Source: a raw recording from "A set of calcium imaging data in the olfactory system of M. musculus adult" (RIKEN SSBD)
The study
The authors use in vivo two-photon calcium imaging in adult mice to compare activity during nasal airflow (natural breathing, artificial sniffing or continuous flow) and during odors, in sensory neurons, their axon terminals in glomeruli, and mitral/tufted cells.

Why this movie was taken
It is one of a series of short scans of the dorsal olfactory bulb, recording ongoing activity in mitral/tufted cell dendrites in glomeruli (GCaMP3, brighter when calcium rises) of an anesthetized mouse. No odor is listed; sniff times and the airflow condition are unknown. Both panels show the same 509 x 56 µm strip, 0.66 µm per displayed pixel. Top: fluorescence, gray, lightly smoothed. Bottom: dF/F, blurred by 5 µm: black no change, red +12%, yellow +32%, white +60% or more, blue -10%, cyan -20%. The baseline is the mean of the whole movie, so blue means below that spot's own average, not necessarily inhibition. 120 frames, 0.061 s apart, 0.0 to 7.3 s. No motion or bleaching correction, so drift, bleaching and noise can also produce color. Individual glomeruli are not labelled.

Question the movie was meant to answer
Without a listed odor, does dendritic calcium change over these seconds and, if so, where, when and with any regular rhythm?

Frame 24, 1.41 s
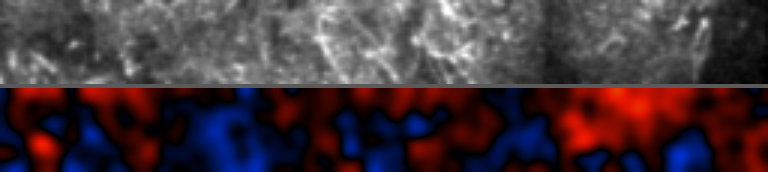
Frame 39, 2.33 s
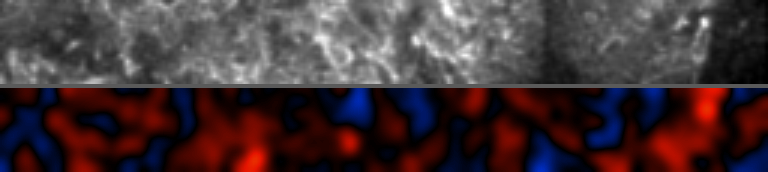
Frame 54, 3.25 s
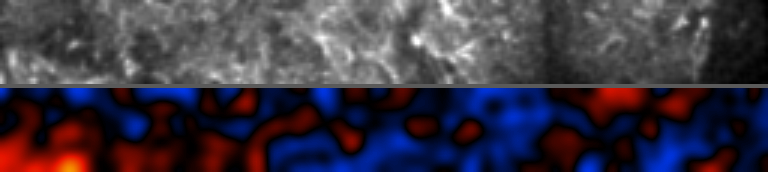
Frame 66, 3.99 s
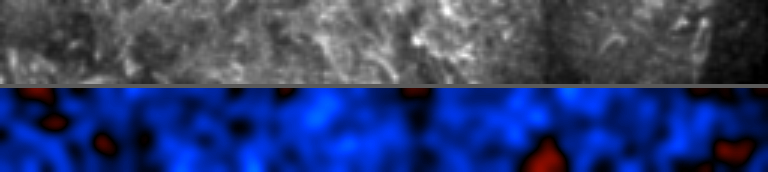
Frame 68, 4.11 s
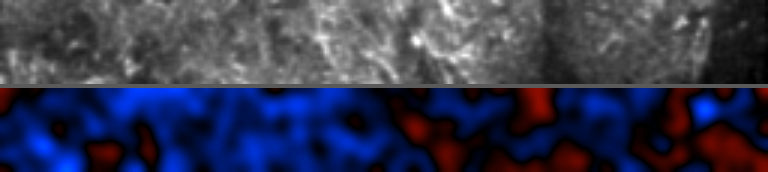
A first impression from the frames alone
The long-edge pattern behaves like a within-frame clock of each pulse. Seen: in falling frames (1.41, 2.09, 4.54, 4.97 s) one long edge stays high; in rising or trough frames (1.84, 2.27, 4.42, 6.56, 6.87 s) the other edge is higher. Established: line-by-line scanning samples the two edges up to a frame apart. Inference: if the first edge is scanned first, the bands show where in the scan the signal turned, giving timing finer than 61 ms. At 5.58 s the high edge differs between tissue toward the opposite end and tissue beyond the gap, as expected if their phases differ. At 4.97 s, however, much of the strip switches at a similar depth across hundreds of µm, nearly synchronous and fast for GCaMP3, which points toward a common brightness or focus component. These bands could therefore separate neural delay from shared motion.

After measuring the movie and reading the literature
Edge stripes mostly come from line-by-line scanning
In four of four movies the bright or dark long edges mostly fit a laser drawing each picture from top to bottom over about 61 ms, so they help time a roughly 2.8-per-second rhythm, but they cannot by themselves show whether that rhythm comes from nerve cells or from shared movement.

What could not be tested comes first: the files hold no scan metadata, breathing trace or calcium-insensitive channel, and motion in depth cannot be measured. The microscope's line timing is therefore inferred, and the origin of the rhythm is open.

The dendrites brighten and dim about 2.8 times a second without a listed odor (2.7-3.0 Hz in four of four movies). The first reader saw one long edge stay bright as the tissue fades and the other edge lead as it recovers. That is so in 9 of 9 named frames, in 94 of 118 frames overall, and in 35 of 39 of the fastest-changing ones. At 5.58 s the high edge is opposite in two territories.

The main cause is how each picture is drawn. A fit with no knowledge of the microscope gives 2.15 ms per row (1.7-2.5); 28 lines in 61 ms would give 2.18. Giving each line its own time removes the link to rise and fall (r 0.71 to 0.08) and nearly halves the edge difference; correcting the wrong way enlarges it. All three other movies share the sign, and 30 of 32 column blocks have a positive delay. The dataset names an Olympus FV1000, so a galvo scan from the displayed top is the natural reading.

The clock is imperfect. Movie 71 fits half the expected delay, and full correction overshoots in two of four movies. Shared timing explains 58% of the edge difference in the main movie. Frame 31 has a local event at one edge, and frame 80, just before the 4.97 s switch, goes against the model.

The claim that the bands separate neural delay from shared motion is not supported. A simulated shared brightness change with no neural content makes the same bands (r=0.99). The 4.97 s switch is only loosely aligned (rows 4-23), and a 6% fall per frame is steep for GCaMP3 but not impossible.

For calcium, the order in which column blocks peak repeats between movie halves more than a shared signal would predict in three of four movies, but not in movie 79; the size of the lags is no greater than the surrogate's in any. I lean to airflow-locked calcium mixed with some tissue movement, without proof.

Respiration-locked mitral/tufted calcium is already in print (PMC7378796; PMC3610170). What remains is practical: correct row times before comparing regions at different heights in these strips.

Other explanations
1. Shared motion, focus or illumination as source of the rhythm (about 0.3 as the main source). AGAINST: repeatable block order in 3 of 4 movies; in-plane shift only about 0.04-0.07 px SD, and motion regressors explain 12-41% of >1 Hz brightness. FOR: motion estimates in several movies peak at the same 2.7-3.0 Hz (coherence there is inflated by the narrow band, and calcium patterns can bias the estimate); block order is not significant in movie 79; axial motion is unmeasured. Either way the bands do not decide: a simulated shared gain with no neural content, scanned line by line, makes them (r=0.99).
2. The 4.97 s switch is too fast for GCaMP3. Undecided. Step rows run from 4 to 23 of 28, with step fits explaining 28-75% of variance in 13 blocks, so 'similar depth' is only loose. Largest falls are 6.0% of mean F per frame; a 200 (320) ms decay constant needs 23% (35%) of mean F to be calcium-dependent, while F then stood only 12.5% above the movie minimum; the calcium-free level is unknown. GCaMP3 decay in myocytes was 222-245 ms.
3. A real top-to-bottom wave, about 0.04: it would have to match one frame per strip and the same direction in 4 movies.
4. Local differences between the edges: real, and likely part of the remainder (fr31, fr80).
5. Display processing: see tried_and_rejected.

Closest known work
Nearest opened: PMC7378796 (passages): two-photon GCaMP6f in anesthetized and awake mice, baseline sniff-locking of OSN terminals, tufted and mitral cells with different phases. Same: odor-free rhythmic M/T calcium. Differs: resonant scanner, flow sensor, no scan-line bands in the passages read. Left as new: only the measurement that scan timing produces the edge bands in these files; no new biology.
PMC3610170 (opened, passages): GCaMP2 M/T imaging, respiration-aligned whole-bulb changes even in clean air, argued not to be hemodynamics or movement. Differs: 4-8 Hz frames, no line timing in the passages read.
PMC7576127 (opened, passages): spike timing finer than the sampling interval from two-photon calcium data. Differs: response model and sampling jitter, not known line times.
PMC13289718 (abstract only): rolling-shutter effect in point-scanning instruments, for in-plane motion rather than brightness.
PMC6201912 (abstract only): strip-based intraframe motion correction of retinal scans.
PMC4630588 (opened, passages): GCaMP3 kinetics.
PMC7043026 (opened, passages): line-scanning trajectories to raise signal quality; no delay correction in the passages read.

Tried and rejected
Display processing: the smoothing, 5 um blur and fixed whole-movie baseline are described as the same for every frame, so they should not tie edge sign to rise or fall or create a 2.2 ms/row delay (inference); blurring can only soften the bands. The effect is also in the gray panel, before the dF/F map. Line-by-line acquisition itself does produce it (simulation).
Reversed scan order: negative R2 in 4 of 4 movies and larger bands after wrong-way correction in 4 of 4.
Lag spread between column blocks: dropped as evidence, because a shared signal plus phase-randomised residuals gives the same spread in 4 of 4 movies.
Even/odd columns gave reliability 1.0 because display smoothing mixes neighbours; replaced by separate 16-column blocks.
Roughness of serialised traces favoured top-first over bottom-first, but shuffled rows scored lower still, so it is not used.
Zero-delay leave-out prediction is r=-1 by construction.
Top-versus-bottom motion delay was inconsistent, -113 to +160 ms.
Derivative skew -0.09 to 0.30: no clear fast-rise, slow-fall signature of calcium.
2 of 32 blocks gave a negative row delay, at low-to-moderate coherence. Bands above 3.3 Hz gave unreliable delays.
Line-time correction by interpolation also blurs, so part of the SD drop is smoothing; the wrong-way control has the same interpolation and goes up.

